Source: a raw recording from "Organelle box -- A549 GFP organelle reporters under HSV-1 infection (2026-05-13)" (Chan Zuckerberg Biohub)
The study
Live A549 human lung adenocarcinoma cells, each well carrying one GFP-tagged organelle marker (eight in all), were left uninfected or given mCherry-tagged herpes simplex virus 1 (HSV-1) and imaged every 3 h by spinning-disk confocal.

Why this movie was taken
It is one of 15 fields of infected well C3 (MOI 3) with the COG8 marker; 9 uninfected fields (well D3) are the control. The collection pairs organelle, label-free, nuclear and virus signals in the same cells. Nobody chose this field for what it shows. Top left: GFP-COG8, a Golgi marker, as a maximum projection that may not span the whole cell depth. Top right: label-free phase reconstructed from brightfield, one plane. Bottom left: virus mCherry, which fills infected cells, one plane. Bottom right: Hoechst (DNA), one plane. There are 8 frames, at 0, 3, 6, 9, 12, 15, 18 and 21 h after virus was added; 0.352 µm per pixel. Fluorescence has gamma 0.7 and fixed contrast, and bright parts can saturate. Bleaching, drift and focus are uncorrected. Cells can move, divide or detach unseen between frames.

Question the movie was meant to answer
Do the COG8 signal, nuclei, cell shape and virus signal change over 21 h after virus addition, and if so when and in which cells?

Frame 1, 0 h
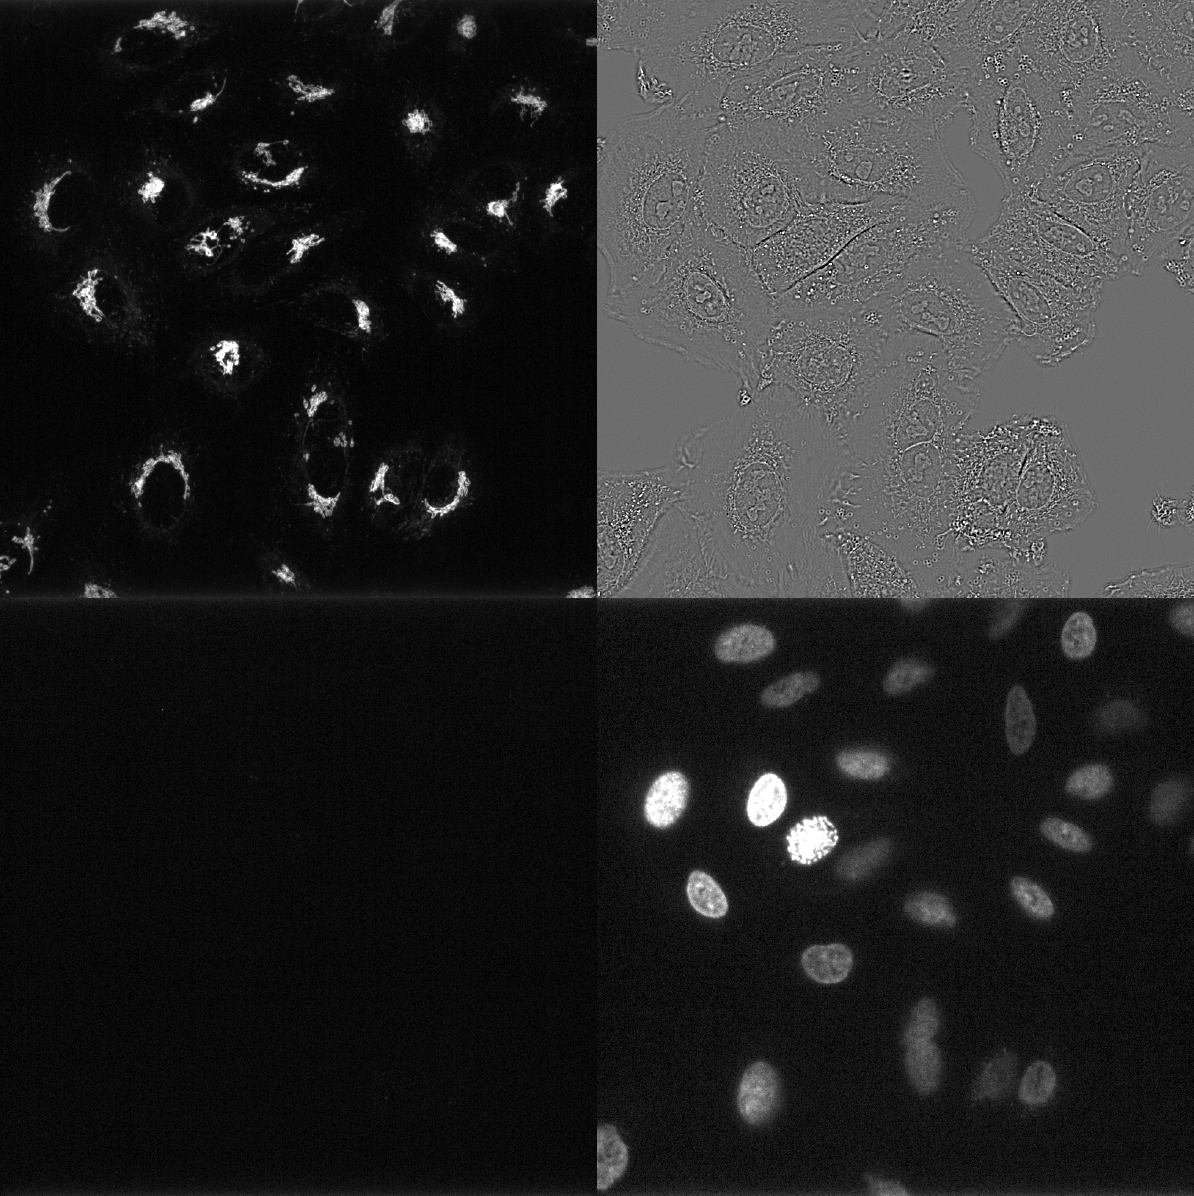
These A549 lung carcinoma cells carry GFP on COG8, a subunit of the COG complex, which tethers vesicles recycling enzymes between Golgi cisternae. The complex therefore marks a Golgi normally held beside the nucleus as a ribbon by microtubules and linker proteins. HSV-1 enters by membrane fusion, rides microtubules to the nucleus, and transcribes and replicates its DNA there; new particles later acquire membrane and glycoproteins through the trans-Golgi and endosomal system. In other studies, late infection fragments the Golgi and pushes host chromatin to the nuclear rim. The experiment asks whether and when that happens here.

At 0 h the cells look uninfected. Virus mCherry is at background, as expected, since the reporter must be made after infection; this says nothing about how many particles have bound. Cells are flat and spread in a subconfluent sheet, with clear nucleoli. Most have a compact juxtanuclear Golgi or a crescent curving round an oval nucleus. One cell is entering mitosis: its chromatin has condensed into bright threads and clumps, probably prophase, and its Golgi is already split into separate pieces. Golgi breakup therefore has a normal mitotic cause too. Hoechst brightness differs widely between nuclei, probably from dye uptake, DNA content and focal plane.

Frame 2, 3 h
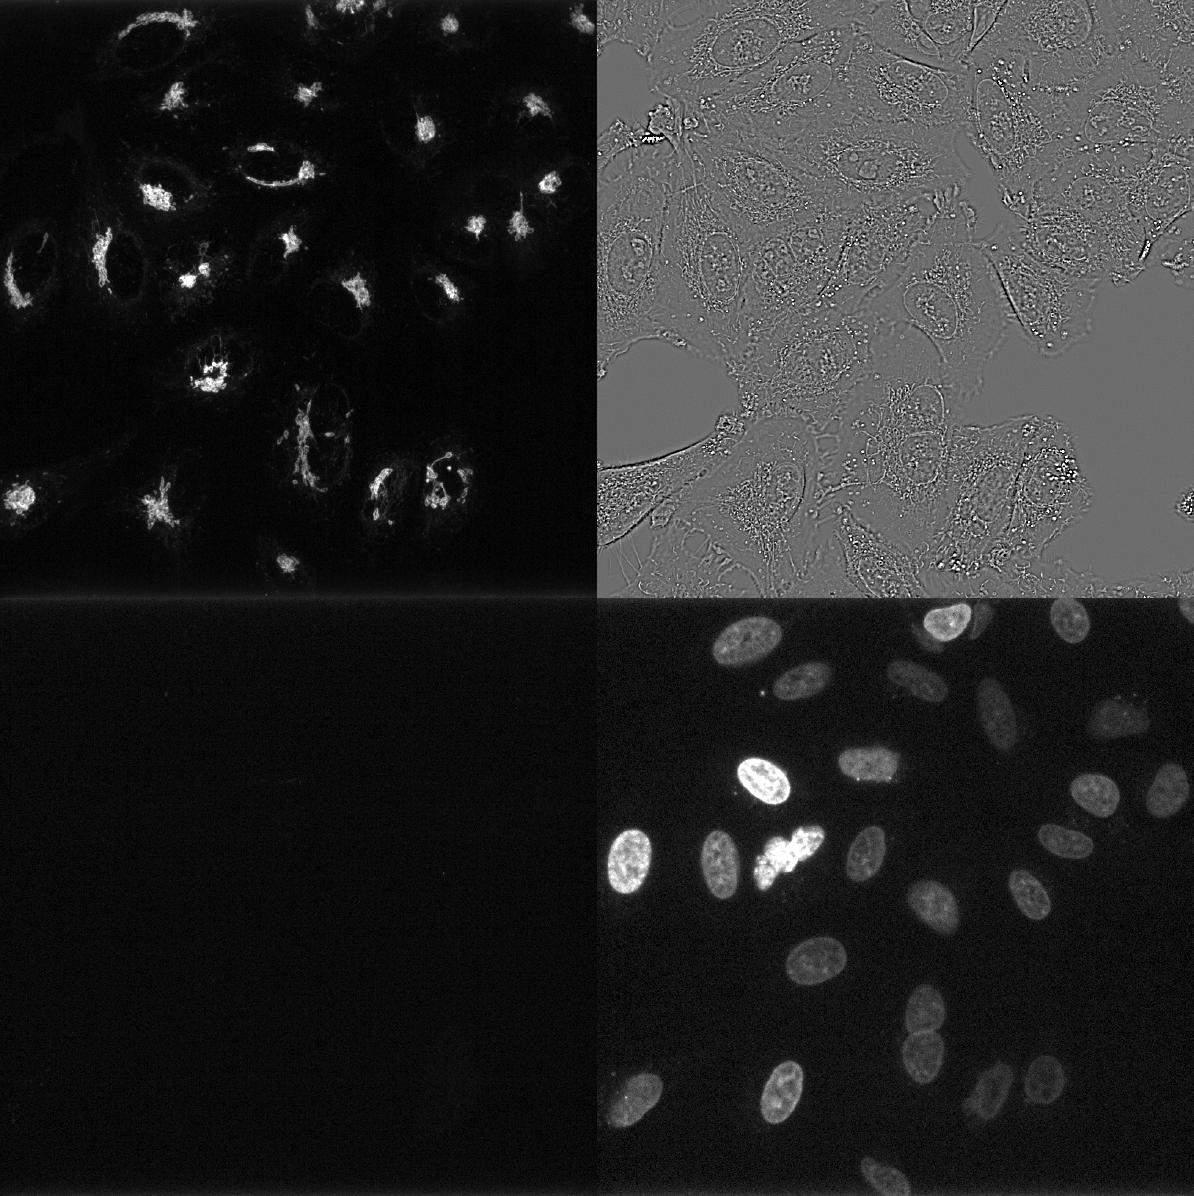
Infection is only just becoming detectable at 3 h. The right-hand cell of the lower-right pair holds a trace of virus mCherry, a faint even fill just above background, while every other cell stays at background. In other studies an immediate-early HSV-1 reporter appears at 2–3 h (PMC7948757), and mCherry onset differs by more than 3 h between cells (PMC5671993), so silent cells may already carry active genomes.

The cell with that trace is also the one whose Golgi crescent has gathered into separate COG8 clumps around its nucleus. This is probably early infection, although ordinary remodelling is possible because other cells are also reshaping their Golgi: most hold COG8 in one juxtanuclear mass, and the lower-left crescent has gathered into a compact star, the opposite of dispersal.

The mitotic cell has left its prophase-like state, and its chromatin now forms bright, irregular lobes that touch. The cell lies flat with a few small COG8 clusters, so it has probably exited mitosis with poorly separated or misshapen nuclei, though the division itself fell between frames. Other nuclei keep an oval outline and textured chromatin, without clear rim displacement; their sharper look is probably focus.

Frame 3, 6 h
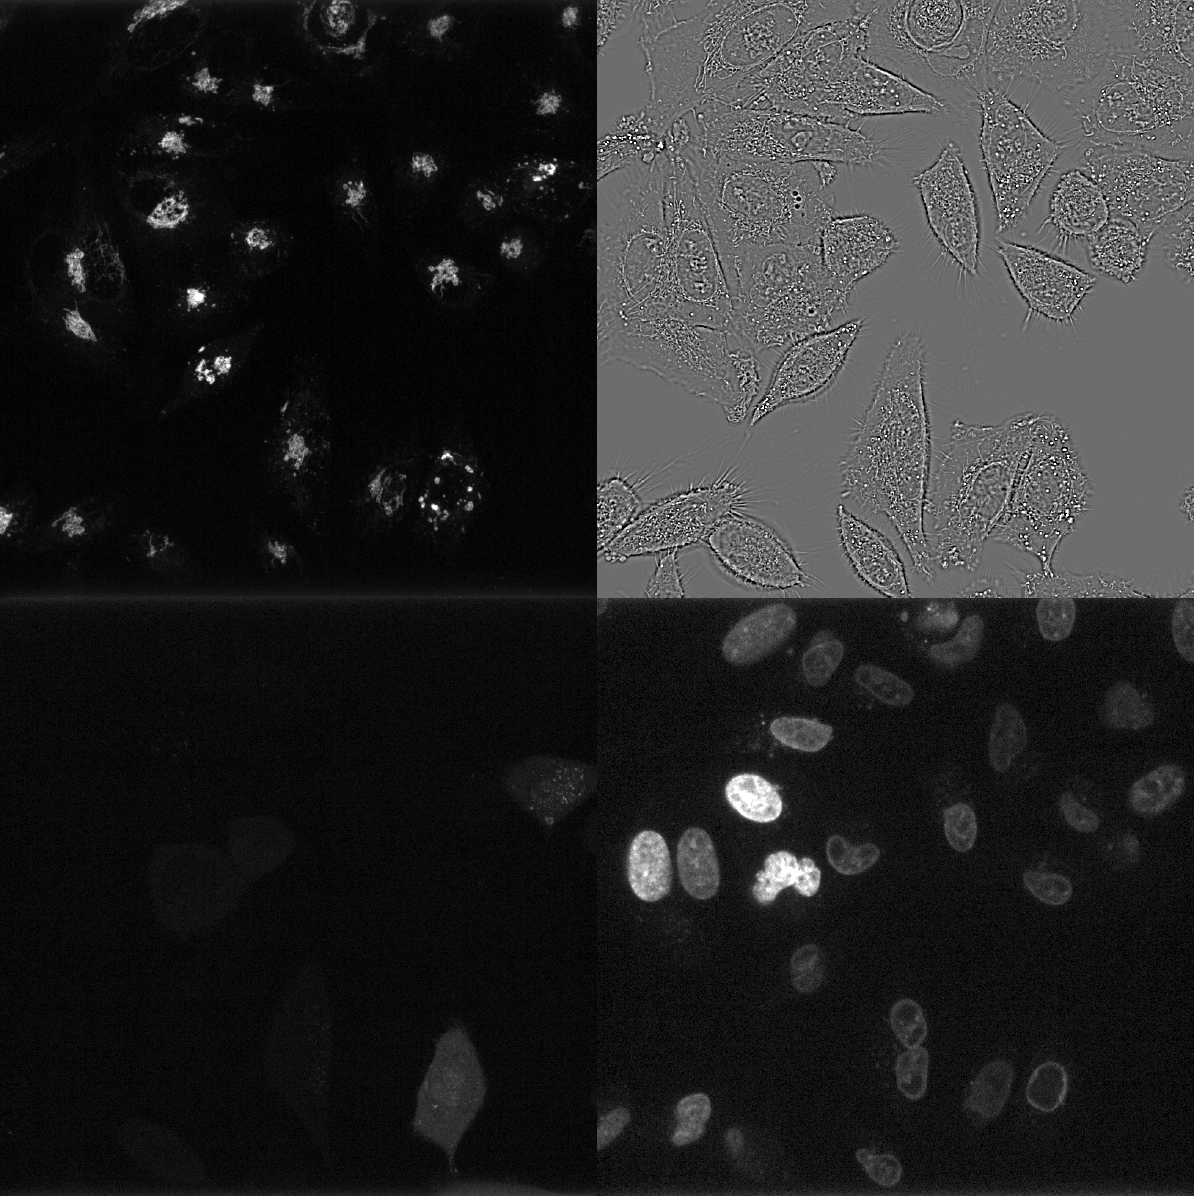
Infection has become visible in some cells by 6 h, at very different rates. The brightest virus mCherry fills the right-hand cell of the lower-right pair. Its Golgi has broken into rounded COG8 pieces scattered around the nucleus, and its Hoechst signal is now a thin rim round a dim interior, as expected when viral replication compartments push chromatin outward. A second positive cell, at upper right, also has clumped COG8. A few others glow faintly, including the once-mitotic cell, its right-hand neighbour and the two-nucleus cell, whose chromatin is becoming rimmed while its Golgi stays mostly together.

Many cells have pulled in their edges, leaving retraction fibres and wider gaps, and several of their nuclei are smaller or indented. Most show little or no mCherry, while the brightest cell remains spread, so retraction does not track reporter level. Uninfected fields imaged at the same times do the opposite and close their gaps, so the retraction goes with the infected well. An early viral effect on adhesion and the cytoskeleton, before the reporter is detectable, is the likeliest cause, though a difference in how the two wells were treated cannot be ruled out.

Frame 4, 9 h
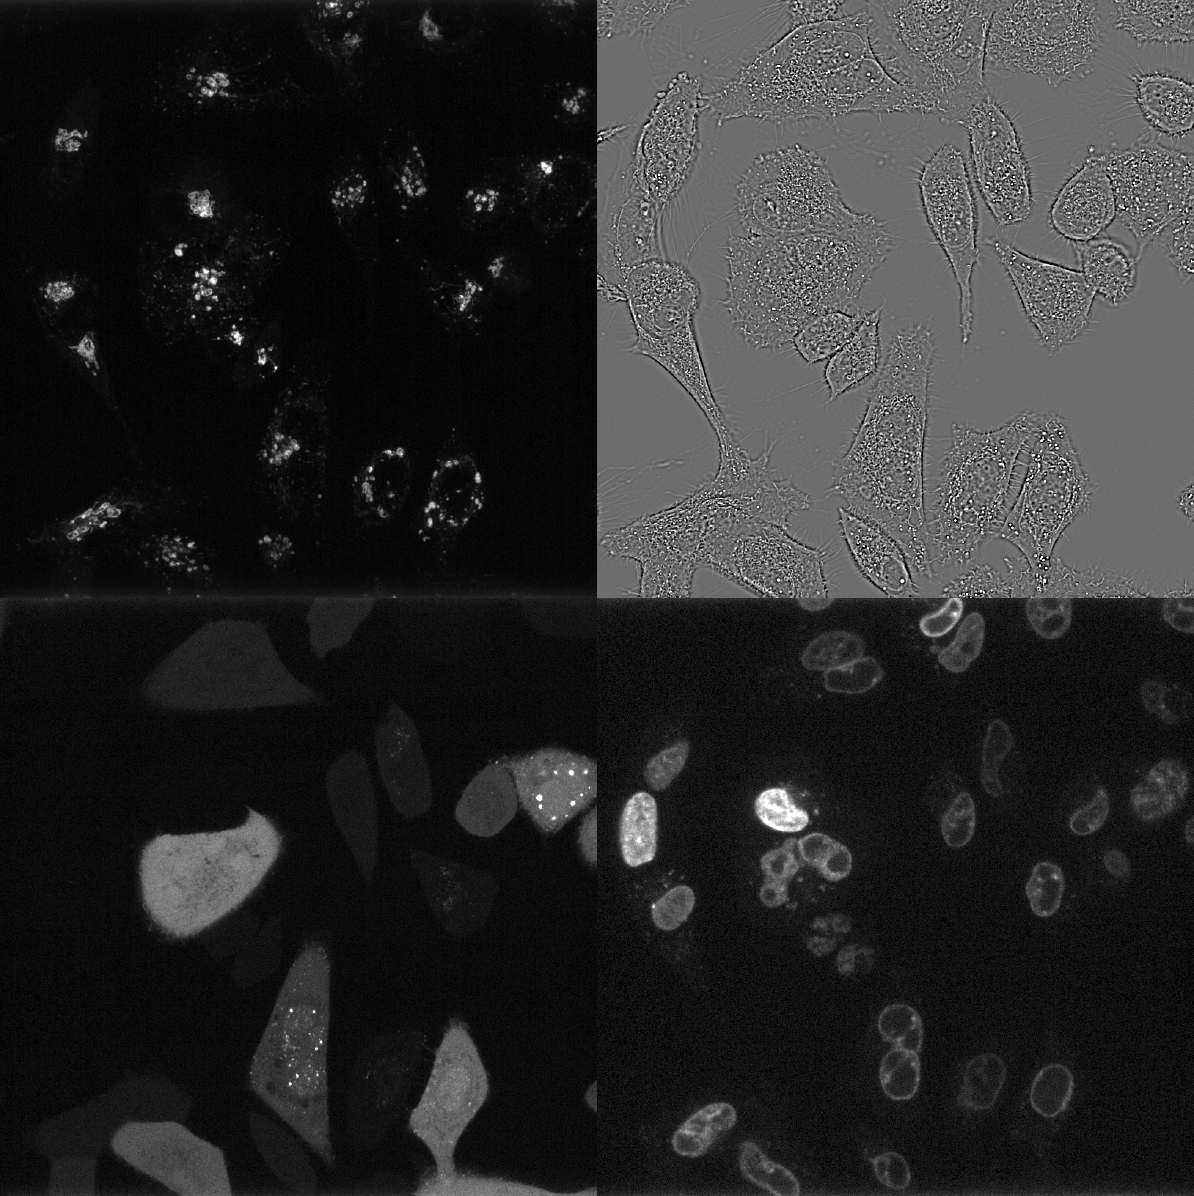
Infection is now reported by most of the field's cells, about two-thirds of the nuclei scored, though still unevenly. Virus mCherry in a central cell that was barely positive at 6 h now rivals the lower-right cell. Where two faint neighbours stood, each with a compact Golgi, COG8 now lies in rounded pieces and scattered puncta, and two rimmed nuclear clusters share one evenly filled outline. The two cells have probably fused, as HSV-1 glycoproteins can cause, though overlap is possible. The left cluster sits where the once-mitotic nucleus was but has lost about three-quarters of its Hoechst signal, so that lineage is likely rather than certain.

In the lower-right pair, the left cell's Golgi has become beads ringing a newly rimmed nucleus while its mCherry is still faint, so organelle change need not wait for strong reporter. The two-nucleus cell has brightened and both nuclei are clearly rimmed, but much of its Golgi remains clustered. Its bright mCherry puncta, like those in the upper-right cell, lie mostly over the nuclei, so they are probably nuclear viral assemblies or aggregates of the reporter.

Cells at left without detectable mCherry keep compact Golgi and textured chromatin, supporting a link to infection. Below the central cell, two small cells replace a spindle-shaped one, probably after division.

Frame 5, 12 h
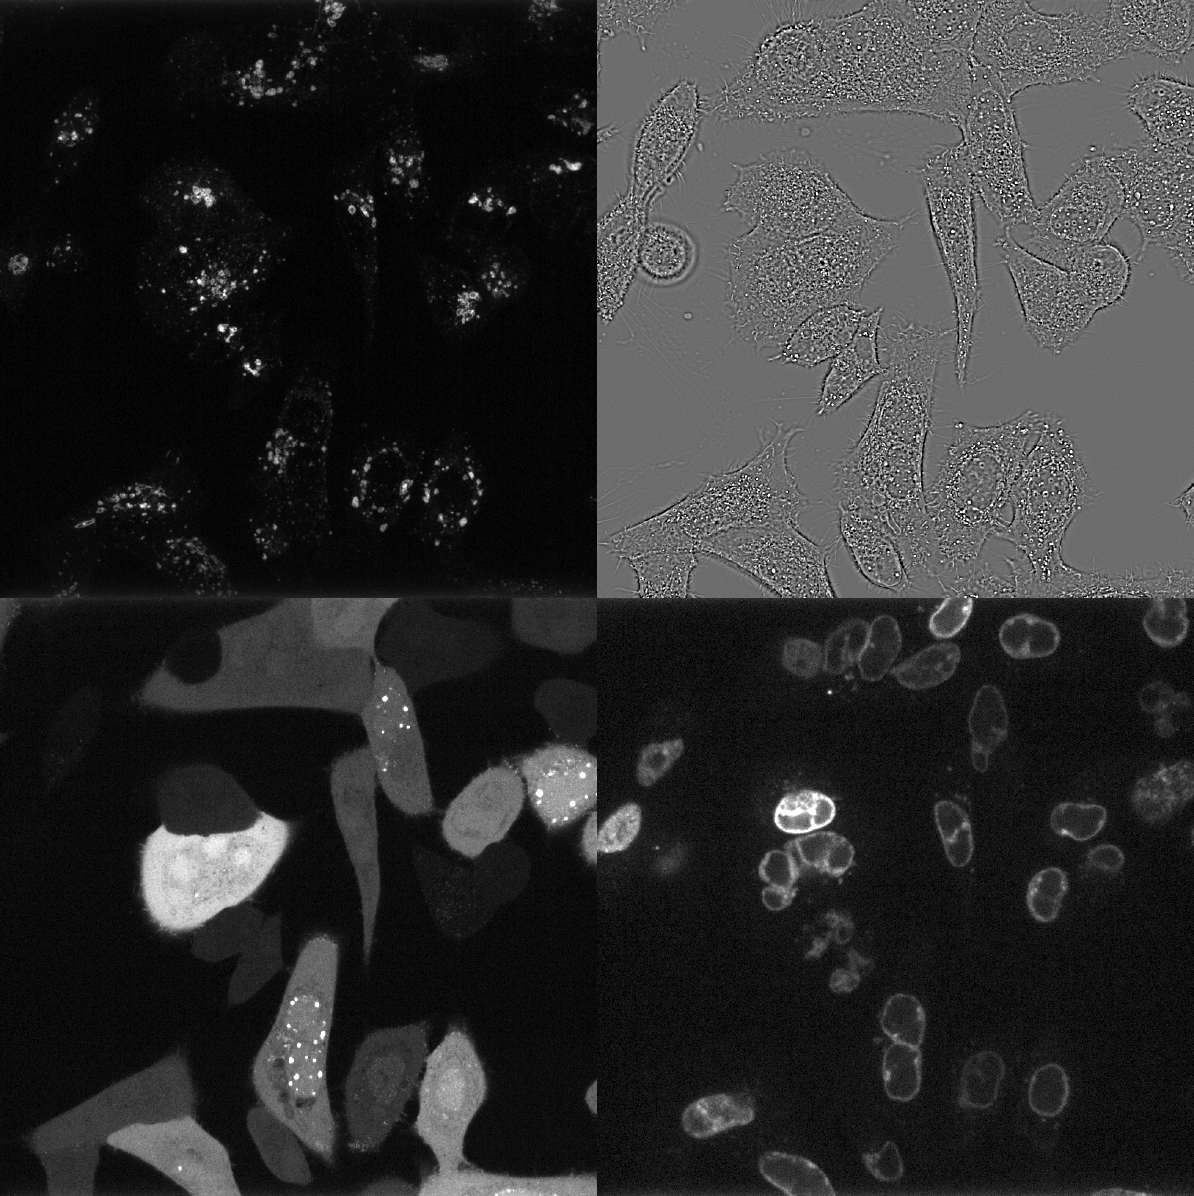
Infection advances on a staggered schedule, and cells that looked unaffected are now being drawn in. The central cell's upper neighbour had a compact Golgi and bright textured chromatin at 9 h. Its virus mCherry is now faint, its Golgi is looser, and its chromatin is pushed into a thick rim and strands around dark voids, probably growing replication compartments. A sharp mCherry step separates it from the much brighter central cell, so these two have not fused.

At the top of the field, a large cell that held two nuclei at 9 h now has three inside one evenly filled outline, so it has probably taken in a neighbour, though overlap is possible. A brighter cell abuts its right side.

The left cell of the lower-right pair has brightened after its Golgi and nucleus changed, confirming that organelle disruption can precede strong reporter. The lower-left crescent has broken into beads as its mCherry rose. Large mCherry puncta now lie over the upper-middle cell's nucleus, as in the two-nucleus cell.

At far left, one cell with barely detectable mCherry has a scattered Golgi, while a mCherry-negative neighbour has rounded up with dispersed COG8, through mitosis or detachment.

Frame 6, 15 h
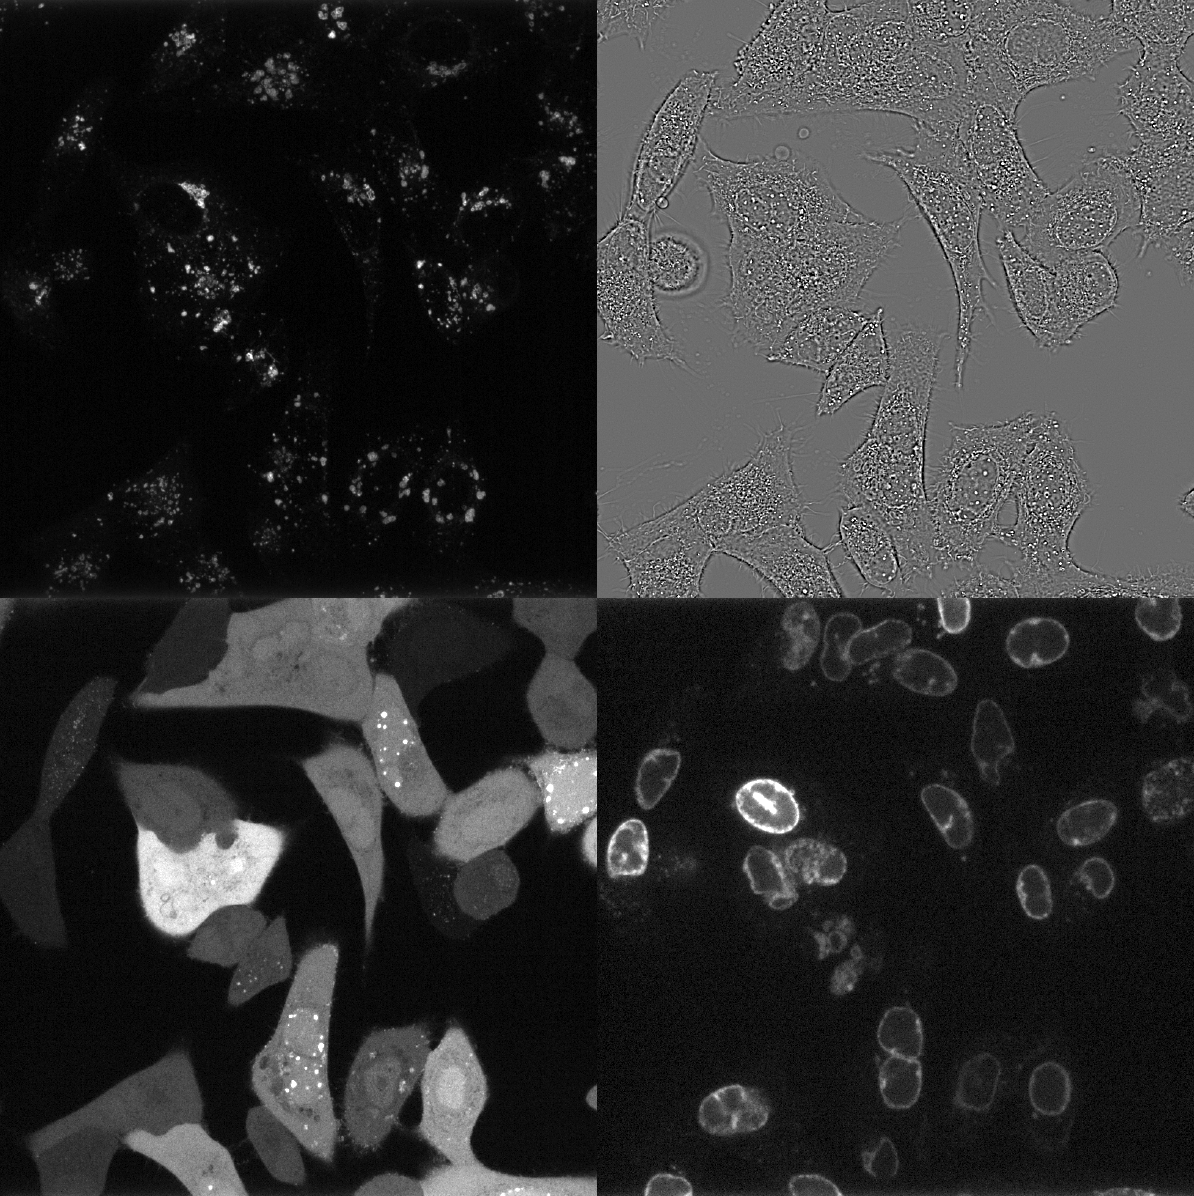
Infection now reaches nearly every attached cell, with nuclei continuing to convert while most cells stay attached and spread across the gaps left since 6 h. In the central cell's upper neighbour, virus mCherry has climbed, and the chromatin has gone from strands between several voids to a smooth rim with one central bar, probably because replication compartments enlarged and merged, as they do in other cells (PMC6832731). Its COG8 nevertheless remains a bright juxtanuclear mass, so nuclear remodelling can precede Golgi dispersal, the reverse of the lower-right cell. The two responses seem not to follow one fixed order.

The large upper cell's mCherry has nearly evened out with the brighter region beside it, consistent with further mixing of cytoplasm.

At far left, both attached cells now show weak mCherry, and their textured chromatin has moved toward the rim, so they were probably late rather than spared. The lower-left cell's Golgi beads have scattered into finer puncta.

In the pair right of centre, only the right cell has brightened sharply, showing that even touching cells progress separately.

The rounded far-left cell remains round and mCherry-negative, without visible condensed chromosomes, which favours detachment or death over ordinary mitosis, though its nucleus is out of focus.

